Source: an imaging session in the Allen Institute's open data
# PV interneurons respond less to front-to-back flow when the mouse runs fast

When a mouse runs forward, the world slides across each eye from front to back. The mouse in this session was a tireless runner. It kept its wheel moving for 86% of 69 minutes, at a median of 36 cm/s, while fields of dots drifted past in different directions. The dots had one fixed speed and were not coupled to the wheel, but on some trials they happened to move in the direction scenery should.

Parvalbumin (PV) interneurons in its visual cortex played down those trials. When a wide field of dots moved front-to-back in unison and the mouse was running fast, PV cells in primary visual cortex gave less than half their usual response. Scrambling 40% of the dots restored it. So did reversing the flow, and so did a pause in running. These cells, often treated as a plain gauge of local activity, depended on the combination of what the eye saw and what the legs were doing.

## The cells and the experiment

PV cells are fast-spiking inhibitory neurons that contact the cell bodies of nearby pyramidal cells. They collect excitation from many neighbours and are broadly tuned, although their connections favour pyramidal cells with similar responses (Znamenskiy et al., 2024, Neuron). They are themselves inhibited by somatostatin (SST) interneurons. A fall in PV activity can therefore mean that less excitation is arriving or that more inhibition is.

This Allen Institute OpenScope session imaged the calcium indicator GCaMP6s in the PV cells of one five-month-old male. It covered two depths, between about 150 and 300 µm, in each of four areas. There were 119 cells: 26 in primary visual cortex (V1), and 27, 37 and 29 in the anteromedial (AM), anterolateral (AL) and rostrolateral (RL) higher visual areas. About 30 likely duplicates, in which a cell showed through at the other depth, are left out.

The mouse had no task. It saw small gratings that mapped receptive fields, then two minutes each of full-screen gratings, grey and black. Then came 2,024 one-second dot trials, half a second apart. Dots filled a wide field, a small central patch or, most often, both, with the patch moving in a different direction. Directions below refer to the wide field unless the patch is named. Coherence, the share of dots moving together, was 100%, 60% or occasionally zero. "Front-to-back" assumes the direction convention of earlier Allen Institute experiments.

Receptive fields were detectable in 98 cells. Those in V1 clustered around the central patch. Those in AL lay about 30° above it, and those in AM and RL nearly 20° below it, with RL's also about 30° to the side. Differences between areas may thus partly reflect where each was looking.

A response here is the rise in fluorescence from dot onset to the second half of the trial, as a percentage of the cell's average brightness. Calcium was still falling from the previous trial, so a response of zero means that a cell held its level. Uncertainties are standard errors across trials.

## 1. Coherent front-to-back flow draws a weak response during fast running

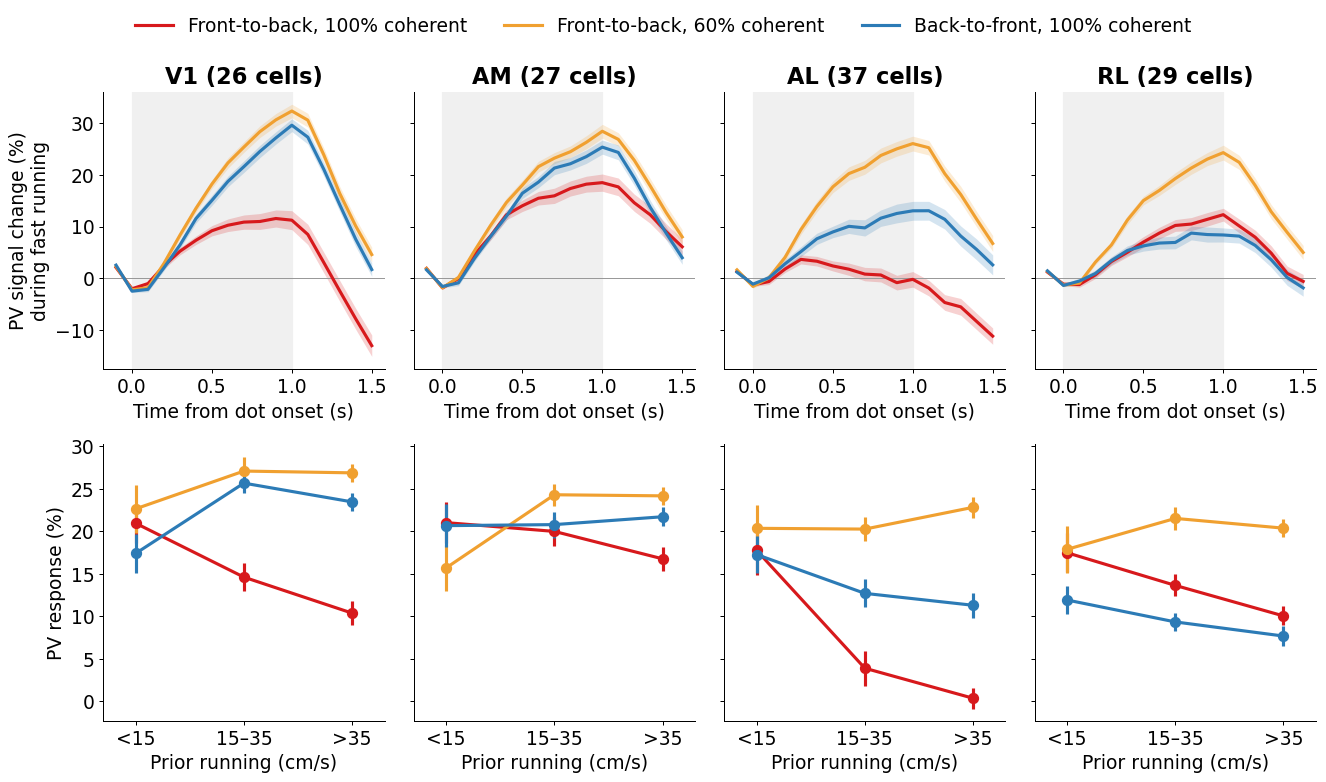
The upper panels show trials that began with the mouse running faster than 35 cm/s. V1 cells responded by 27% to front-to-back dots at 60% coherence, but by only 10% at full coherence (84 and 87 trials). Most of these trials included a patch moving another way, but the gap was at least as large without one. Fully coherent flow in the opposite direction gave 23%. In AL, full coherence cut the front-to-back response from 23% to about zero. It cut RL's from 20% to 10% and AM's from 24% to 17%. Of the 119 cells, 90 responded significantly less to the fully coherent version and nine responded more. In V1 the two responses rose together for 0.2 s and had separated by 0.3 s.

The lower panels show the dependence on running. When the mouse had been moving slower than 15 cm/s, the gap closed. V1 then gave 21% to coherent and 23% to partly scrambled flow, and AL gave 18% and 20% (27 and 34 trials). V1's gap was absent if the mouse stayed slow, but returned (14 ± 5 percentage points) on the half of these trials in which it ran on. As speed rose, the gap widened more for front-to-back flow than for other directions in 112 cells, significantly in 48. No cell significantly did the reverse. Mispairing trials with running speeds almost never produced so strong a dependence in any area.

A change in behaviour during the trial does not explain the gap. In 80 fast trials with no slowing below 25 cm/s and no detected saccade, it was still 19 ± 2 points in V1 and 24 ± 2 in AL. It survived allowing for pupil size and eye position. It appeared in both halves of the session, at both depths, and in bright and dim cells.

The selectivity has limits. Coherent downward flow also cost V1 cells about six points, at any running speed, and the two downward diagonals cost 9 and 13. AL cells responded almost as weakly to coherent upward flow (4%), and RL cells as weakly to back-to-front flow as to front-to-back. And most slow trials were brief pauses, which say little about true rest.

One reading is that cortex discounts the visual motion that the animal's own movement predicts. Other work shows that some V1 neurons respond when flow halts during running, although whether this reflects prediction or ordinary tuning amplified by running is debated (Horrocks et al., 2023, Philosophical Transactions B). Here too, running could simply strengthen a suppressive input that prefers this direction. Either way, a uniform change in gain is not enough, since V1's responses to the two horizontal directions changed with speed in opposite ways.

## 2. The weakening in V1 comes from the wide field

Sixteen V1 cells had receptive fields centred within 10° of the middle of the patch. For them, front-to-back motion had opposite effects depending on where it was. With fully coherent dots and neither region moving front-to-back, they responded by 22%. Front-to-back motion in the patch, with the surround going elsewhere, raised this to 29 ± 2%. Front-to-back motion in the surround, with the patch going elsewhere, lowered it to 13 ± 1%, close to the 9 ± 2% for front-to-back motion everywhere.

The cells did not simply prefer small stimuli. Fifteen of the 16 responded more to a full field of dots than to the patch by itself, which barely drove them in any direction. Their receptive fields probably reach well into the surround. Nor did V1's PV cells clearly flag a patch moving against its background, which added only 3 ± 2 points over uniform flow. Within a moving surround, the patch's direction mattered to 19 of the 26 V1 cells but to only four of the 93 cells elsewhere, as their receptive field positions would predict.

The weakening probably comes from a mechanism that sums motion over a large region. SST cells are a candidate. In slices, activating a broad stretch of layer 2/3 drives SST cells strongly, while PV cells receive heavy inhibition and fire little (Hakim et al., 2018, eLife). In awake mice, running increases SST responses to large stimuli (Dipoppa et al., 2018, Neuron). Those two properties could supply the dependence on extent and on running, though not the preference for one direction. SST cells were not recorded, so this is a guess.

## 3. Outside AM, most PV cells prefer disordered motion

Even for upward, downward and back-to-front motion, perfect coherence was usually the weaker stimulus. Going from 60% to 100% coherence lowered the average response from 16% to 11% in RL, from 15% to 9% in AL and from 24% to 22% in V1, where downward motion made most of the difference. Across these areas, 55 of 92 cells significantly preferred the noisier dots and 19 preferred the coherent ones. Dots with no common direction at all drove the population at least as well as 60% coherence did.

For these three directions AM went the other way. Its response rose from 15% to 18%, with 15 of 27 cells preferring full coherence and four preferring noise. Coherence preference was a stable trait of each cell, correlating at 0.95 between the two halves of the session.

A preference for noise is what pooling could produce. Mixed directions excite many differently tuned pyramidal cells, and a PV cell that sums them could receive more than it does from one direction alone. Excitatory neurons respond to coherence most strongly in dorsal-stream areas and in the lower visual field (Sit and Goard, 2020, Nature Communications), and AM's PV cells may inherit that preference. This cannot be the whole explanation, because AL and RL are dorsal-stream areas too, and the RL cells looked equally low yet preferred noise.

## 4. Full-screen gratings push V1's PV cells below their grey-screen level

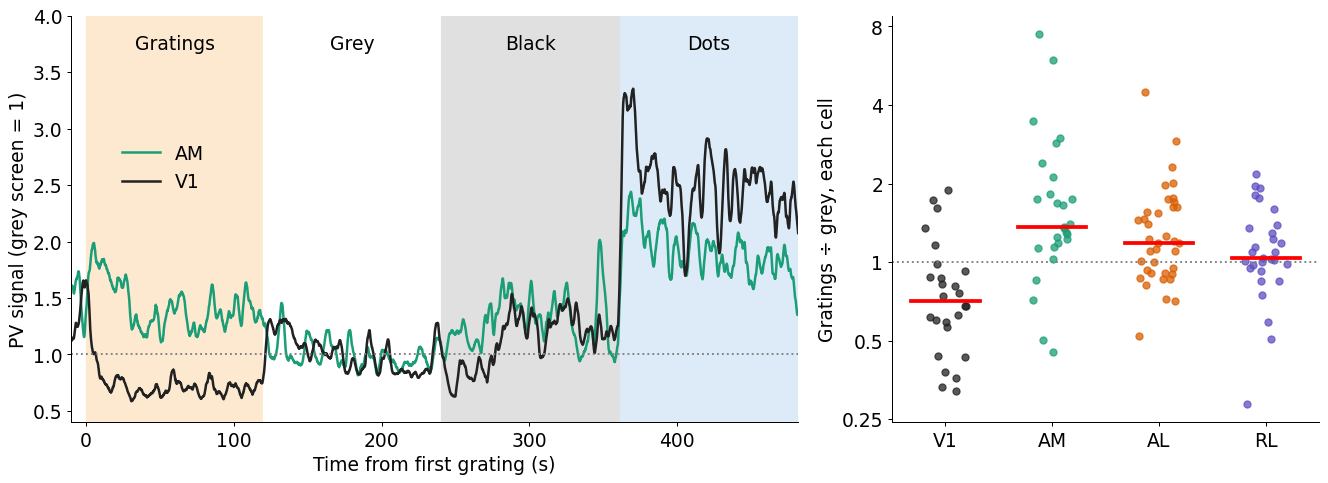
High-contrast drifting gratings are a standard way to excite visual cortex. Here each grating gave V1's PV cells only a brief lift at onset. Over roughly the first ten seconds of the series their signal sank, and it stayed low until the gratings ended, recovering within about three seconds. In 21 of 26 cells it lay below the level on the grey screen that followed, with a median of 0.71 times that level (the red bars mark medians). The ratio was 0.62 at matched running speeds and 0.79 against only the last minute of grey. Pupil size was nearly the same in both periods.

At the same time, 23 of 27 AM cells were above that grey-screen level, with a median ratio of 1.36. They were about as high just before the gratings and on the black screen, however, so this need not be excitation by gratings. AL and RL were mixed, at 1.19 and 1.03. The V1 cells were far from unresponsive, since the first two minutes of dots, apparently on a darker background, raised them to 2.6 times their grey level.

SST cells respond strongly to high-contrast full-screen gratings (Millman et al., 2020, eLife), which again makes them a plausible source of suppression in a running mouse. One result counts against a single shared mechanism. The V1 cells most suppressed by gratings were not those most weakened by coherent dots (rank correlation 0.05). There was also only one grating period, of one spatial and temporal frequency.

## 5. V1's PV cells share a direction bias only when motion is fully coherent

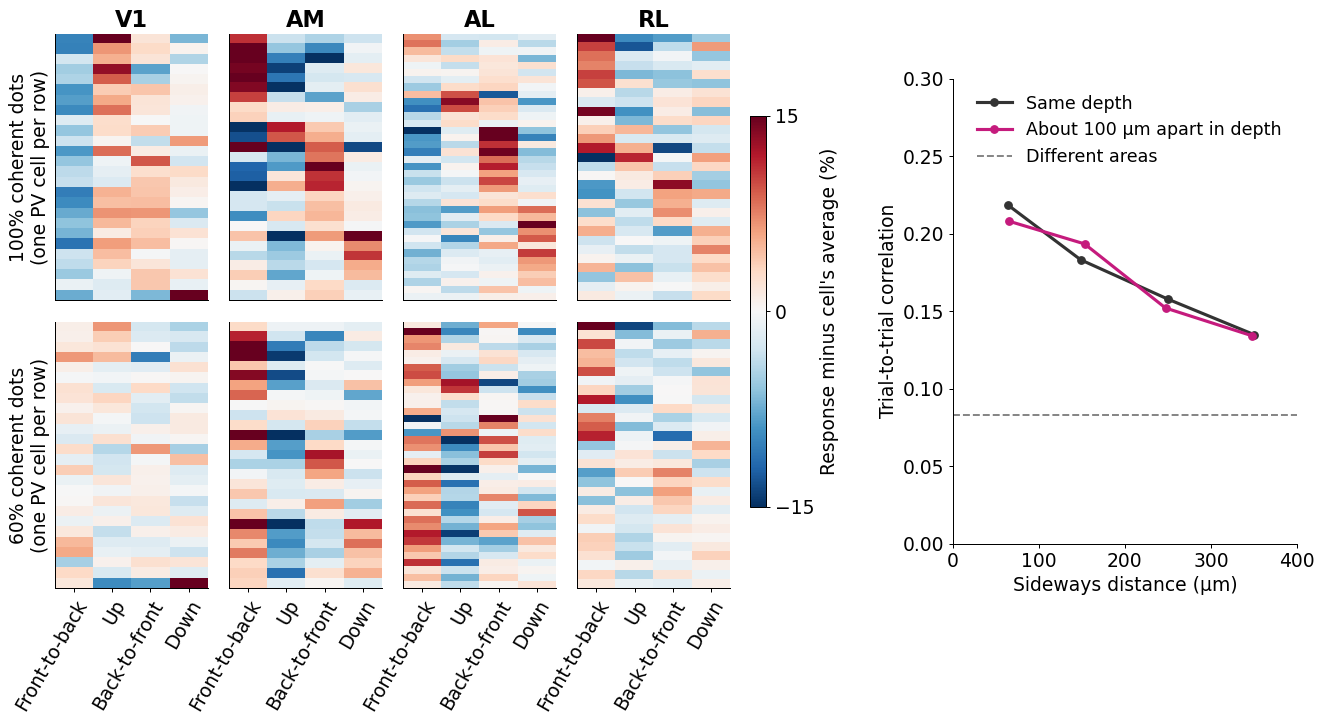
With fully coherent dots, direction significantly affected about nine in ten cells. Together the 119 cells identified which of four directions had been shown on 89% of held-out trials, against 25% by chance. Running, pupil and eye movements alone gave 50%, and discounting them left the cells' accuracy unchanged.

The coloured panels show responses in the second half of the session, with cells ordered by their first-half preference for coherent dots. At full coherence V1 is nearly uniform. Front-to-back was the weakest direction for 25 of its 26 cells in the first half and for 21 in the second. The direction profiles of two V1 cells correlated at 0.71 on average. The value was only about 0.1 in AM and RL and 0.2 in AL, although each cell repeated its own profile well (median correlation of about 0.9 or more between halves).

At 60% coherence V1's shared bias vanished, with profiles correlating at 0.02. Cells in the higher areas stayed tuned and grew more alike (0.23 to 0.35). Front-to-back was now the best direction for 57 of those 93 cells, against 25 at full coherence.

V1's uniformity thus largely reflects the weakening by coherent flow. PV cells in the higher areas probably draw on different groups of direction-tuned neurons, with a lean towards front-to-back motion that full coherence masks.

## 6. Shared fluctuations fade gently with distance

The right-hand panel above shows how pairs of cells varied together from trial to trial, beyond what the stimulus and measured behaviour explain. The correlation was 0.22 for cells less than 100 µm apart sideways, 0.14 beyond 300 µm and 0.08 between areas. The decline was weak in AM and RL and not significant in V1. It was clear only in AL, where blurred images may have mixed neighbours' light. Pairs averaged 0.18 both within and across depths. That does not imply columns, since the 100 µm between depths adds little to most pairs' separation, and equal fading in all directions fits as well.

PV cells probably sample broad, overlapping pools of excitatory neurons. Nearness did much less for direction tuning, which was detectably more alike among neighbours only in RL.

## 7. The mouse surges, then slows, with front-to-back flow

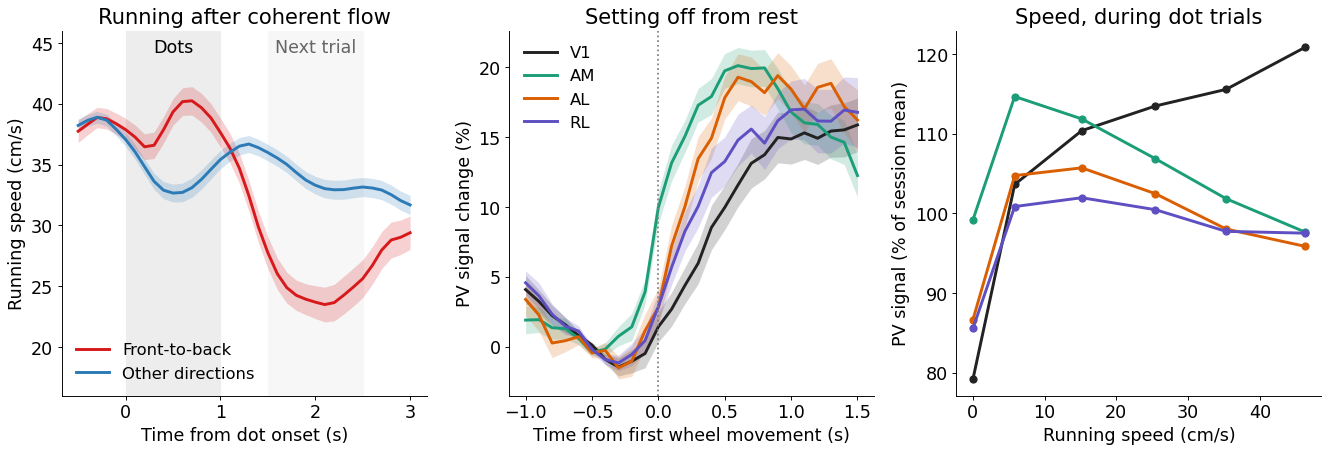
The left panel shows trials on which the mouse was already running. Coherent upward, downward or back-to-front flow made it slow briefly. Coherent front-to-back flow instead brought a small surge, leaving it 5.6 ± 1.3 cm/s faster by comparison late in the trial. It then braked, and about a second after the dots vanished it was 9.4 ± 1.4 cm/s slower. It came almost to a halt after 36% of these trials, against 18% for those three directions (141 and 400 trials). Near-halts were not special to this flow, though, as they also followed about 30% of trials with diagonal flow or only the small patch. Between the session's halves, the surge faded from 10 to 2 cm/s while the braking grew from 6 to 13 cm/s.

A guess is that the mouse takes this flow as evidence of its own progress and reacts to losing it. But the slowing began shortly before the dots ended, so it could also be the natural end of a burst of strides. The size of the PV response on a given front-to-back trial did not reliably predict the braking. And at 60% coherence, when PV cells responded fully, front-to-back flow still left the mouse nearly 5 cm/s faster than the other three directions did. Nothing here suggests that the weak PV response drives the behaviour.

## 8. AM's PV cells rise first when the mouse sets off

Across 66 starts from rest (middle panel), PV signals rose by 16 to 20% in every area, beyond their usual response to dots. AM was already up by 3.9 ± 0.9% a tenth of a second before the wheel moved, and reached half its peak at the first movement. AL and RL got there about 0.2 s later and V1 0.38 s later (95% interval 0.29 to 0.50 s). AM's lead over V1 depended on the scene, being about 0.2 s before the dot trials began and nearly 0.5 s during them.

The higher areas seemed to care about getting going. Their cells rose by 5 to 9% across some 200 brief pauses from which the mouse ran straight on, but showed no lasting rise when it stayed stopped. The rise also occurred in the ten pauses made in front of a black screen, so it needs no patterned stimulus. Accordingly, most cells were more active at 5 to 20 cm/s than above 40 cm/s. During receptive field mapping this held for 102 of 119 cells, including 22 in V1.

Dots reversed the relation in V1 (right panel), where 23 of 26 cells were now more active at high speed. In the higher areas, 70 of 93 still favoured low speed. Running's effect on V1 is known to depend on visual context, although most PV cells respond to it even in darkness (Pakan et al., 2016, eLife). V1's PV cells here behaved as if fast running amplified their visual input. AM borders parietal and retrosplenial cortex and may receive a movement-related signal more directly. Its lead need not mean planning, since posture can shift before the wheel turns.

## What this adds up to

In this one mouse, PV cells reported more than the amount of visual motion. In V1 they were driven hard by disordered dots, sank under uniform gratings, and responded weakly to wide front-to-back flow during fast running. AM's cells stayed active under gratings, often favoured coherence and led the others when movement began.

The flow effect was found by exploring this session, with one small field of view per area and a mouse that chose its own speed, and needs confirming in other animals. Its consequence is also open. If PV cells are following their pyramidal neighbours down, the whole circuit grows quieter during such flow. If they are being inhibited selectively, pyramidal cells may be released just then. Recording pyramidal and SST cells under the same dots would tell these apart.

